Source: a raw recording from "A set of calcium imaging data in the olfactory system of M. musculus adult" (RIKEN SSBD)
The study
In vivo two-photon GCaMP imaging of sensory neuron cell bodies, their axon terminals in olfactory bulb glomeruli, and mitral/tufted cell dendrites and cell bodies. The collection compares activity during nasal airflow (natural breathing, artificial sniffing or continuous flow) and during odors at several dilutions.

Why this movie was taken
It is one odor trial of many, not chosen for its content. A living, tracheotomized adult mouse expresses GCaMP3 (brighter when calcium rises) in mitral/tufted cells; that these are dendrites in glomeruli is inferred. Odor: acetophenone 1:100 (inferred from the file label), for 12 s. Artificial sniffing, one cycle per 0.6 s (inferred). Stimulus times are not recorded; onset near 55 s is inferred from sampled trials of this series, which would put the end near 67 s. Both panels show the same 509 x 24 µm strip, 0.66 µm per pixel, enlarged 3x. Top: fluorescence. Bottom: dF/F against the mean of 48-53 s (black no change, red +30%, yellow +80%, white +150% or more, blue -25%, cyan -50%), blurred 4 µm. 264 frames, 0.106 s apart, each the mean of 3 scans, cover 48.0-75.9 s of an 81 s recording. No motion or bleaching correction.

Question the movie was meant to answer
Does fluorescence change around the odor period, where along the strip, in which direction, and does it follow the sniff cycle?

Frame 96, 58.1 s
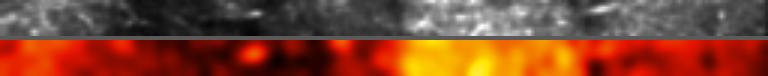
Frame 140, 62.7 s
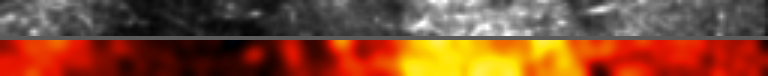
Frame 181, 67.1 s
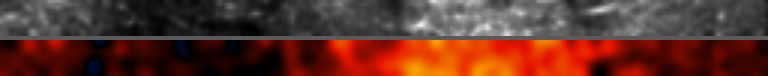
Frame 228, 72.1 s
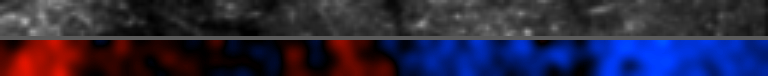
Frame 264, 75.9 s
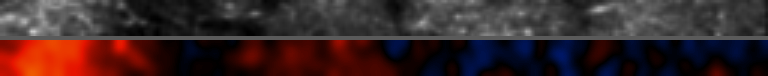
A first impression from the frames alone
Airflow pulses are nearly abolished for about 3 s after odor, then return. Seen: this tuft pulses before odor, responds during odor, then is below its mean by about 67.3 s and stays near -20% with almost no rhythm until about 70 s. Its pulses regrow to roughly pre-odor size by 75.9 s while its level climbs back to near its mean. Other tufts keep pulsing meanwhile, so airflow evidently continued. Inference: steady bleaching or drift would not remove and restore a rhythm. Adapted sensory neurons losing their airflow response as well, or lasting GABAergic inhibition, could. If the receptors that sense odor also mediate airflow responses, loss of both would point to the sensory neuron. The return of pulses would then be a readout of recovery from adaptation.

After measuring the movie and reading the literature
Sniff rhythm briefly fades after a smell ends
At one spot in a mouse's olfactory bulb, the small signal that follows each artificial sniff dropped to about a fifth of its usual size just after a 12-second smell ended and only partly to almost fully grew back within eight seconds, in all four trials examined; the cause is untested.

What is not tested comes first. No movie shows the sensory terminals, transmitter input, a drug, another odor or a flow trace, so the cause of this effect and its site remain inference. The evidence is four trials at one site, apparently in one animal.

Before odor, the far region of the strip follows each artificial sniff with a pulse of about 12% dF/F; odor raises its level and more than doubles its pulses. After odor the level falls below baseline and the rhythm shrinks. In 4 of 4 trials the first full window after offset is 0.13-0.23 of the pre-odor size in the main far tuft and 0.08-0.25 at the far end, whereas no pre-odor window fell below 0.60. All 21 columns of the region show it in every trial, and so does the gray panel.

The first reader's timing needs trimming. Near-silence lasts about 2 s. Half recovery comes 3.4-5.7 s after offset, and return to about pre-odor size is seen in one trial of four (0.96 and 0.88); the others end at 0.62-0.83.

Averaging three scans, blurring and the choice of baseline cannot remove a rhythm from one region and spare another. Fine contrast persists, although pattern correlation drops, as it does in the seam tuft. The left tuft pulses 1.6-1.8 times more than before odor in 4 of 4 trials, so air kept moving. It and the middle tuft are enhanced, possibly by lingering odor, and are not neutral controls.

Low level and lost rhythm partly reflect one change. Silencing sniff pulses seen through a slow indicator should lower the mean by 1.0-2.1 times the pulse loss. The far end fits in 4 of 4 trials, the main far tuft in only 1 of 4, with a larger fall in the other three. The tuft therefore probably loses some tonic signal too.

Sensory adaptation would explain the joint loss and agrees with published links between mitral/tufted suppression and reduced glutamate and with peripheral habituation. Against its simple form, the seam tuft has the largest odor response but keeps 0.51-0.96 of its rhythm, and the far tuft pulses fully until odor ends. Bulbar or intrinsic suppression is almost as likely.

The nearest paper opened, PMC13066794, already reports suppression after odor of mitral/tufted glomeruli that the odor excited. What remains is narrow: the clean-air sniff rhythm itself fades and regrows. I did not find this in print, but the source paper and the odor-afterimage paper could not be read. I rate it a reproducible new case of a known kind.

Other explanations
1. Bulbar inhibition or intrinsic after-suppression (about 0.4). For: a weak responder is the most suppressed; PMC13066794 argues OFF suppression exceeds sensory adaptation; in PMC8578712 suppressive responses survive GABA-B block and vanish with glutamate blockers. Against: input not imaged, and suppressed calcium usually accompanies reduced glutamate (PMC8059884).

2. Lingering acetophenone exciting A and B and suppressing D and E (contributor, about 0.25; overlaps the others). For: B pulses at 4-6 times baseline, waning. Against: A does not wane while D recovers.

3. Indicator nonlinearity compressing pulses at low calcium (sole cause about 0.05). Could exaggerate the loss; not excluded as a contributor.

4. Motion, defocus or bleaching (about 0.03). Against: contrast 0.94-0.96 in 4 of 4, shifts at most 0.8 displayed pixel. For: fine-pattern correlation in the far region drops to 0.76-0.83, partly recovering later; C drops similarly (0.81-0.83) without equal rhythm loss.

5. Airflow stopping at the valve switch (about 0.03). A's rhythm is 1.62-1.79 times baseline in 4 of 4. A brief single-cycle disturbance just after offset is possible and was excluded from the windows. Changed airflow affecting regions differently cannot be tested without a flow trace.

6. Processing (about 0.02). Each frame averages 3 scans (0.106 s, 5.7 samples per cycle); this and the 4 µm blur damp pulses equally before and after and would not spare A. The dF/F baseline (48-53 s) sets the zero level but not the rhythm ratio; the gray panel shows the same loss. The detector offset was not subtracted, so absolute percentages are uncertain. The excerpt truncates recovery.

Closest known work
Nearest opened: PMC13066794 (passages). Same: M/T dendritic glomerular calcium in mouse, acetophenone among the odors, ON-responding glomeruli suppressed after odor for seconds. Differs: 5 s odor, GCaMP6f, population geometry. Left as new: only that the clean-air sniff-locked rhythm itself shrinks and regrows, timed here at one site; I did not find that in the passages read.

PMC8059884 (passages opened): M/T suppression usually with reduced glutamate; scored to 0.5 s after offset, no rhythm recovery.
PMC8578712 (passages opened): suppression survives GABA-B block, lost with APV+NBQX; not post-odor airflow.
PMC4585128 (passages opened): habituation after 30 s odor is peripheral; tests odor responses, not clean-air pulses.
PMC7378796 (passages opened): baseline sniff-locking; no post-odor loss in passages read.
Others opened in passages, no equivalent found: PMC5719977 (28), PMC3610170 (31), PMC4672005 (20), PMC6397952 (26), PMC7335155 (35), PMC13116878 (22).
PMC3761593 (odor afterimage): attempted, unavailable, so an earlier report there is not excluded.

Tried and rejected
- Chance fluctuation: the first post-odor window is far below every pre-odor window in 4 of 4 trials, although other3 dipped to 0.60-0.67 before odor.
- Colour decoding or baseline artefact: same loss in the gray panel.
- Local patch or ROI choice: 21 of 21 columns below 0.5.
- Failure to detect: the same fit finds the rhythm before and during odor, in A afterwards, and in D after recovery.
- Airflow stop: A keeps pulsing in 4 of 4.
- Defocus: contrast preserved, though pattern correlation drops.
- My own claim that lost pulses fully account for the low level: narrowed, since D exceeds the model in 3 of 4.
- Complete recovery by 75.9 s: holds in 1 of 4 only.
- A and B as neutral controls: rejected, both enhanced after odor.
- Source paper and a prior report of rhythm loss: searched, not found.

